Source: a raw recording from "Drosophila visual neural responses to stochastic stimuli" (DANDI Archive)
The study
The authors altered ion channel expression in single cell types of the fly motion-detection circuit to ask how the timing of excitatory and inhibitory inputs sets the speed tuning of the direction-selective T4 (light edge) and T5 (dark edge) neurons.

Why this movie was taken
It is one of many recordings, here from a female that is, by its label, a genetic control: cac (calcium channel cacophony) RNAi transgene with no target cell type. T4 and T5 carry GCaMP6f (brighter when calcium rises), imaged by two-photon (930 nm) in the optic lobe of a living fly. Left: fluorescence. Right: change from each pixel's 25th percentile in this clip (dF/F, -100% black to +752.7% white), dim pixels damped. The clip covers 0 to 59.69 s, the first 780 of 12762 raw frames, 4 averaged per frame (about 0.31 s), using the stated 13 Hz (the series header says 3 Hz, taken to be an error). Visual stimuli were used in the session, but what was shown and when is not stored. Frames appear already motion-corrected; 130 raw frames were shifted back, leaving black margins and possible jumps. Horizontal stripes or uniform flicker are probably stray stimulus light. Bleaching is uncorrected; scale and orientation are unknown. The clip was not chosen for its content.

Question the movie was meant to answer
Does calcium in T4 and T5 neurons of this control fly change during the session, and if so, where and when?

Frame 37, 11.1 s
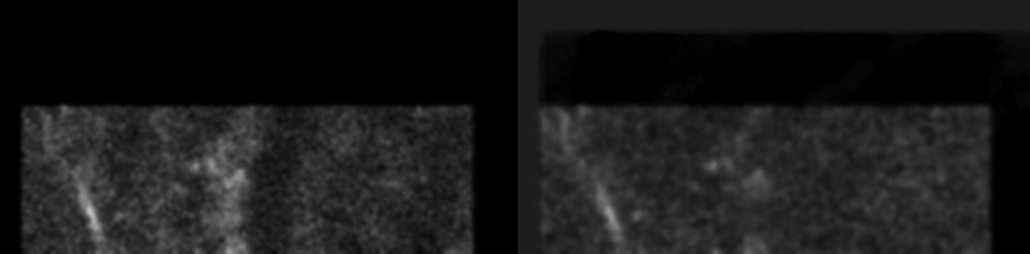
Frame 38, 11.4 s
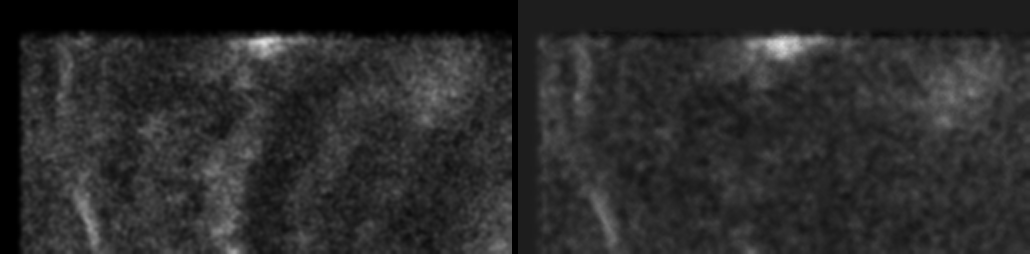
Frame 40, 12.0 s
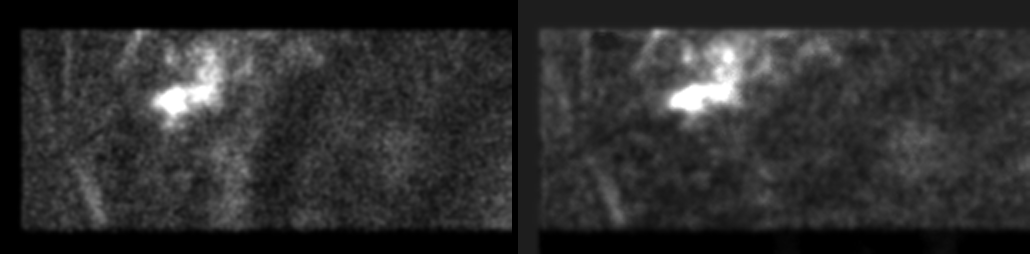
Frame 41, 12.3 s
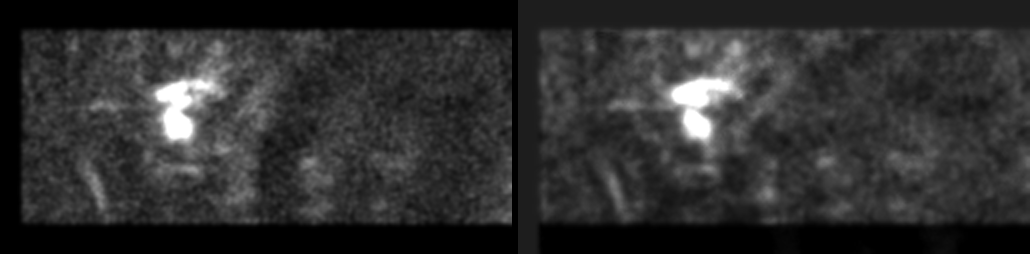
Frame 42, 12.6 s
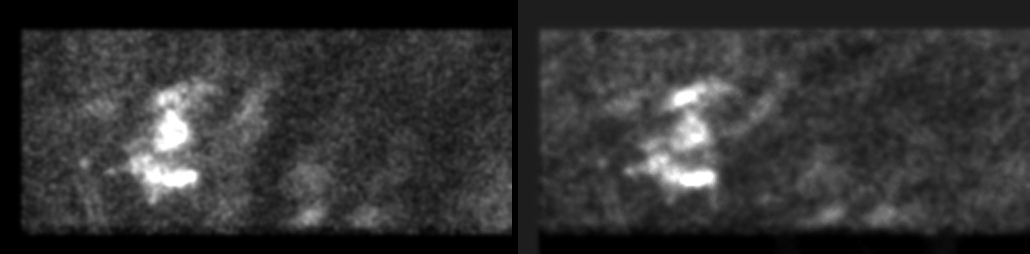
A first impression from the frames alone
Bouts recur about every 12 s in an order that looks like light and dark edges paired by direction. From the notes, bouts begin near 8.3, 20.6, 32, 44 to 46 and 56.3 s, a roughly regular spacing. The background rises, falls, rises, falls and begins to rise again, while the main sweeps run down, down, up, up. The simplest reading is a light edge and then a dark edge in one direction, followed by the same pair in the opposite direction. This is an inference that would recover much of the missing stimulus log. It predicts that the bout at 56.3 s opens a pair with a new direction. The downward shift at 32 to 34 s inside the third bout does not fit a single upward edge and needs its own explanation.

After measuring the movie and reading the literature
Light and dark edges alternate, then probably reverse
In all six flies the stray background light brightens, dims, brightens and dims on a shared schedule, and in the main fly and three others the nerve activity sweeps one way during the first bright-dark pair and mostly the opposite way during the second, as if the same edges had come back in reverse.

The tests this claim needs are a shared background schedule, a reversal of sweep direction without hand-chosen bands, later bouts, and the stimulus log. The last two cannot be run. The reversal test gave a mixed result: my first version failed in all six flies because its windows missed the reversed sweeps. After correcting the windows, three of the five other flies exceeded time-shifted controls, one of them in two of three window lengths; the main fly was marginal, and two flies showed nothing.

The firmest result is the background. Its polarity runs up, down, up, down in six of six flies, 24 of 24 bouts, and each fly follows the mean of the others at zero lag (r 0.66-0.94). rec_15982497 follows least well and briefly brightens where the others dim. Separate animals sharing a schedule points to the stimulus. In the main fly the background crossings are not evenly spaced (11.1, 11.7, 16.9 and 9.5 s).

Within the main fly's bands, fronts run down at 11-13.5 and 24-26 s and up at 34-36.5 and 46.5-48.5 s, and positions in a pair are active about 12 s apart. The second sweep is weak, and the inner band runs the other way in the third bout because an early event occupies it. The bands were drawn after looking. Under fixed windows, 5 of 12 bands across five flies keep all four signs, including 2 of 3 in the main fly.

Dominance shifts from inner to outer band between pairs in the two flies measured, although the main fly's second sweep does not follow. This fits lobula plate direction layers, but the anatomy was not tested.

The predicted new direction at 56 s is not supported: bout five resembles bout one most in five of five other flies, although the main fly disagrees and only 3.7 s is visible.

Movement cannot explain reversals in rec_15983163 (at most 3 px) or rec_15982399 (at most 9 px), but the main fly moved by up to 27 px and lost parts of frames, so its details are less reliable. Frame averaging cannot reverse a front, and the short excerpt cannot establish a period.

The best reading is a light and dark edge in one direction and then both in the opposite direction, about 75% likely. The source paper could not be opened. The nearest paper opened describes T4/T5 sessions starting with light and dark edges in four directions. What remains new is at most the order and timing in this archive, probably already in the authors' Methods: useful bookkeeping, not new biology.

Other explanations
1. Spontaneous travelling activity: about 2%. Against: shared schedule at zero lag in 6 of 6 flies. 
2. Tissue movement makes the fronts: about 3% overall. Against: fronts reverse in rec_15983163 (3 px or less) and rec_15982399 (9 px or less). For: it may distort the main fly, with up to 27 px in sweep 1 and about 13 px during the 32-33.5 s shift. 
3. Bars or gratings rather than edges: about 10%. Against: background holds its level between sweeps. 
4. Alternating luminance, but a different direction order: about 20%. For: 2 of 5 other flies show no reversal, sweep 2 is weak or wrong-signed in rec_15983157, whole-field support in the main fly is marginal. Against: strong reversals in rec_15982399 and rec_15983163. 
5. Background is mostly neuropil calcium: about 10%. For: gradual rises; rec_15982497 brightens at 20 s. Against: sustained plateaus and similar levels in different planes. 
6. A new direction opens at 56 s: about 35%; evidence given above. 
7. Several edges or two eye regions per light bout: open. For: early inner-band event at 32-34 s in the main fly and rec_15982399, and early right-hand activity in rec_15983157. A single edge does not explain these.

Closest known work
Nearest opened: PMC13211874 (passages). T4/T5 recordings there 'always started by showing ON and OFF edges moving into four directions of motion used for the automated ROI selection'. Same: a session-opening edge block. Differs: another study, 20 degrees/s, four directions; here two opposite directions are inferred in 48 s. 
PMC7069908 (opened, passages): T4 prefers light and T5 dark edges, one direction per lobula plate layer (reviewing Maisak et al. 2013). Same: explains shared bands within a pair. Differs: no schedule. 
PMC5582866 (opened, passages): direction selectivity about 0.8 per layer, also with ON and OFF edges. Same biology; different protocol. 
PMC5047565: abstract only. 
Left as new: only the inferred timing and order for this archive, possibly already in the unopened Methods.

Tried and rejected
Whole-frame mean: affected by black margins in the main movie, so dim pixels were used. Whole-bout peak maps mixed early and late events. Kymograph bands and per-sweep windows were chosen after looking at the data, so they are not independent proof; quiet windows mostly had too few pixels, but a few gave high rank correlations by chance (up to 0.87, n=19). Band-free test, first version: failed in all flies because windows were misplaced. Corrected version: mixed result as given. Five-movie limit used; later bouts and the stimulus code were unavailable, so the full block period could not be tested.
PROCESSING: averaging of four frames blurs time to 0.31 s but cannot reverse a front. Sweeps were measured on the fluorescence panel, not dF/F. There is no projection across depth. Shifting 130 raw frames back, with black fill, could distort the main fly's bouts 1-3. The 60 s excerpt limits any claim of periodicity.

